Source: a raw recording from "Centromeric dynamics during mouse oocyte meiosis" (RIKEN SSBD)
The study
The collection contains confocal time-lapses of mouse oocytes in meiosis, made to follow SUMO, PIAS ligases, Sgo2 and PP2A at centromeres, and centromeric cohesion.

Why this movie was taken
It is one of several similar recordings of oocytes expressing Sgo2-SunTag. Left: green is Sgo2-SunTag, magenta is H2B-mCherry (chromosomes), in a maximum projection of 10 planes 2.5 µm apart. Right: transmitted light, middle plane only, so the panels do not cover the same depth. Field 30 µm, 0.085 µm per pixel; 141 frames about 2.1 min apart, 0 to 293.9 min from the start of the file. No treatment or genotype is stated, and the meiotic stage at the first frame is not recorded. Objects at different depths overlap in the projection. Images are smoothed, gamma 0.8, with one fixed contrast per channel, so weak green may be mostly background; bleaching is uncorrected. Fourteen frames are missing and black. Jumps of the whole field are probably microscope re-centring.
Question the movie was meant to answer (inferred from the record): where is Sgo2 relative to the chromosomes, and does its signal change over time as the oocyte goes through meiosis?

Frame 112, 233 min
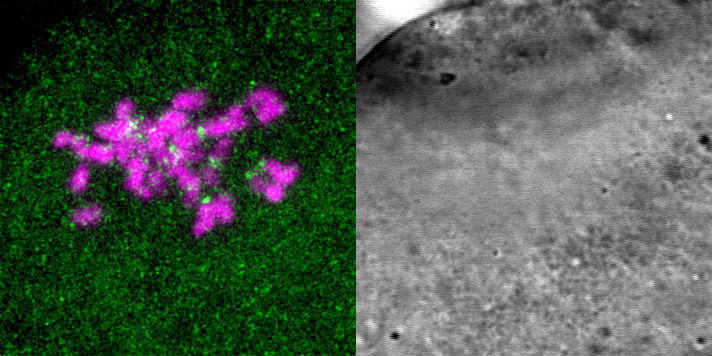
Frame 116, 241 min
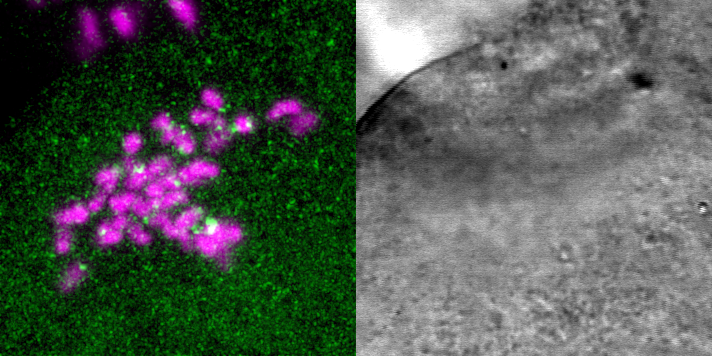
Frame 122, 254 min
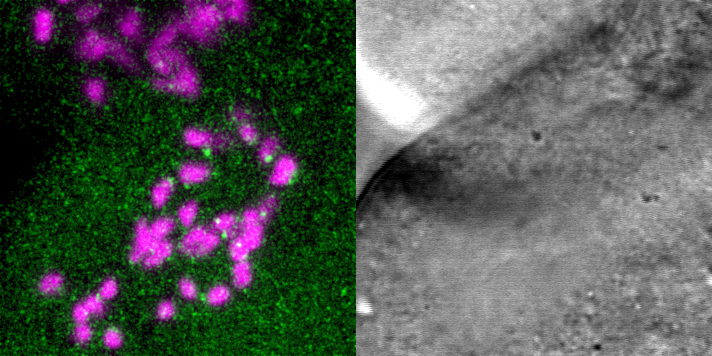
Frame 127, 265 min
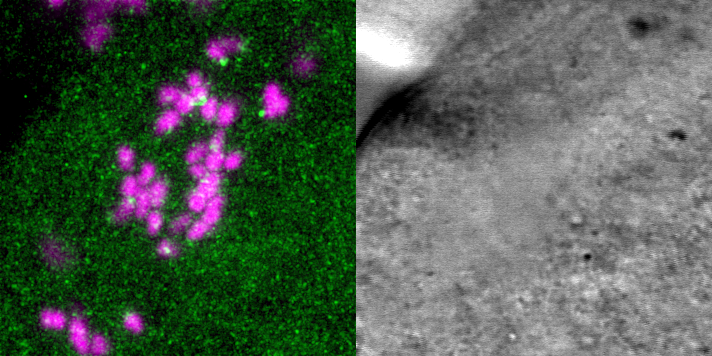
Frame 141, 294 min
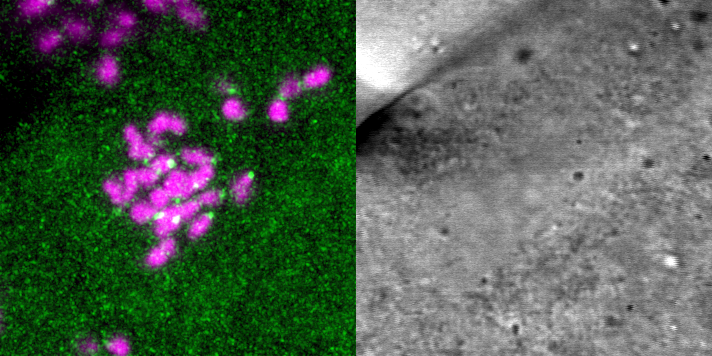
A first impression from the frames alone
Sgo2 is bright at the tips of what may be already separated sister chromatids. Frames: from about 254 min the set holds many short single bodies, more than the roughly 20 dyads expected, and several carry one Sgo2 focus at one tip (260, 269, 277, 294 min). Knowledge: Sgo2 with PP2A protects centromeric Rec8, and dyads should stay joined until anaphase II. Inference: if these are single chromatids, sister cohesion failed while Sgo2 was absent or weak (about 134 to 206 min), and Sgo2 returned too late to help. It would then mark centromeres without reporting cohesion. Dyads seen edge-on, or lobes counted separately, are the main alternative.

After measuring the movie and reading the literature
Sgo2 seen on probably separated sister chromatids
In two of four filmed mouse egg cells, chromosome halves that should stay joined after the first division appear to be apart, and a protein meant to protect their joint is seen again near the tip of under half of the clearly outlined pieces.

Mouse oocytes should leave meiosis I with dyads whose sisters stay joined until anaphase II; arrested controls in print show 20. The decisive tests, kinetochore counts in z-stacks, Rec8 spreads and treatment labels, cannot be run here. What follows is inference from projected H2B and Sgo2 in four oocytes.

Lobe counts do not settle it: the detector finds 46 and 49 in L21 and L22 but also 37 in L10, whose V-shaped dyads are visible. Using each movie's own anaphase I dyads as ruler, late bodies shrink to 0.55 and 0.67 of dyad area in L21 and L22, and stay at 0.92 and 1.0 in L10 and L5. Total H2B over the median isolated body gives about 38 and 37 bodies, against 18 and 17. So in 2 of 4 oocytes most sisters have probably separated. Caveats: integrated H2B per body also falls to 0.79 in L10, isolated bodies favour small ones, and some late L21 bodies are still dyad-sized.

Projection merges overlapping bodies, which lowers counts, but end-on dyads and the 2.5 um plane spacing can make bodies look small, and a focus at another depth can be assigned to the wrong body. The same projection applies to L10 and L5, so it is unlikely to create the difference. Clipping differs between movies and could affect its magnitude.

Sgo2 foci lie near the ends of clear rods: 0.86 and 0.87 of the half axis in L21 and L22 against about 0.5 for random points, while in L10 they lie inward. Only 26 of 68 rods in L21 and 126 of 273 in L22 carry a detected focus, and a looser earlier L21 selection showed no end effect.

The causal story is weaker. Small pieces appear by recondensation, frames 96-108 in L21 and 62-69 in L22. But L10, the one oocyte that can test it, also has a window with 0-1 visible foci and keeps dyads. The visible gap is therefore not sufficient; undetected Sgo2 remains possible. A SUMO perturbation would fit the dataset and a cited result, yet no treatment is recorded. Weaker protection in meiosis I, hinted by fewer early foci, and poor oocyte quality remain open.

The nearest paper already reports equal centromeric SGO2 on single and paired human chromatids, 'independent of cohesion', and SGO2 loss and reloading between the divisions is published. What remains is a live mouse instance in two oocytes, possibly already shown in the unread source paper.

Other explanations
1. Edge-on dyads, lobes counted separately: about 0.1. Against: size and H2B content fall in L21 and L22 over many frames and orientations, and not to that extent in L10 or L5. For: raw lobe counts are similar, and size bias in isolated bodies remains.
2. Bleaching or clipping: the half-maximum size and the within-frame ratio largely cancel fading. But L10 and L5 are more saturated at anaphase I (24-35% of chromosome pixels vs 3-6%), which enlarges bodies and could blunt a fall; their V-shaped bodies are seen by eye. Contributes to magnitude, unlikely to make the difference.
3. Failed polar body or nondisjunction: a separate chromosome set is seen in L21 and L22 and body size would not halve; some nondisjunction of L21's unaligned chromosomes is possible. 0.05.
4. Weak protection already in meiosis I as the cause: 0.3. L21 and L22 show fewer early foci (3-8; 16-17) than L10 (28-32), though contrast differs by movie and L21's field is partial. Bodies still dyad-like at anaphase I argue only weakly against it, because weakened cohesion may fail later.
5. Reporter overexpression, phototoxicity or poor oocyte quality (L21 had unaligned chromosomes in meiosis I): 0.15. L10, with more visible foci, is intact.

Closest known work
Nearest, PMC7617652 (passages opened): human MII oocytes; centromeric SGO2 is comparable on single and paired sister chromatids, 'independent of cohesion', also after MPS1 inhibition in meiosis I. Same conclusion; differs in species and in resolving a pericentromeric bridge pool that does track cohesion. Left as new: a live mouse instance only.
PMC12436617 (passages opened): mouse Sgo2 is displaced at meiosis I exit and recruited again by metaphase II; low Sgo2 and/or SUMO may maintain cohesin. Same gap; its single sisters come from uninhibited separase.
PMC5612927 (passages opened): single sisters after Mps1 inhibition, with Sgo2 localisation impaired in meiosis I.
PMC2652116 (passages opened): male mouse SGOL2 disappears around telophase I/early interkinesis and reloads; no separation.
PMC8629431 (passages opened): removing centromeric Rec8 gives single chromatids after meiosis I.
PMC8013787 (passages opened): arrested meiosis II mouse oocytes show 20 dyads.

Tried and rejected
Raw lobe counts: not discriminating. The top/sd Sgo2 measure returned -inf and was dropped; the expected-false-foci column in the same call was 0 throughout and was not validated, so it is not relied on. L22 anaphase I number estimates (about 36-48) came from only five isolated bodies with both sets overlapping and are not used; L21's 22.5 is from a field that cuts the sets. The looser L21 tip test was negative; the stricter one, requiring elongated bodies under 4.5 um2 in frames 122-141, was run afterwards and was positive, so it is a second selection, not a pre-planned test. Tracking a splitting dyad was not done: overlap, 2.1 min spacing and missing frames 118-121.

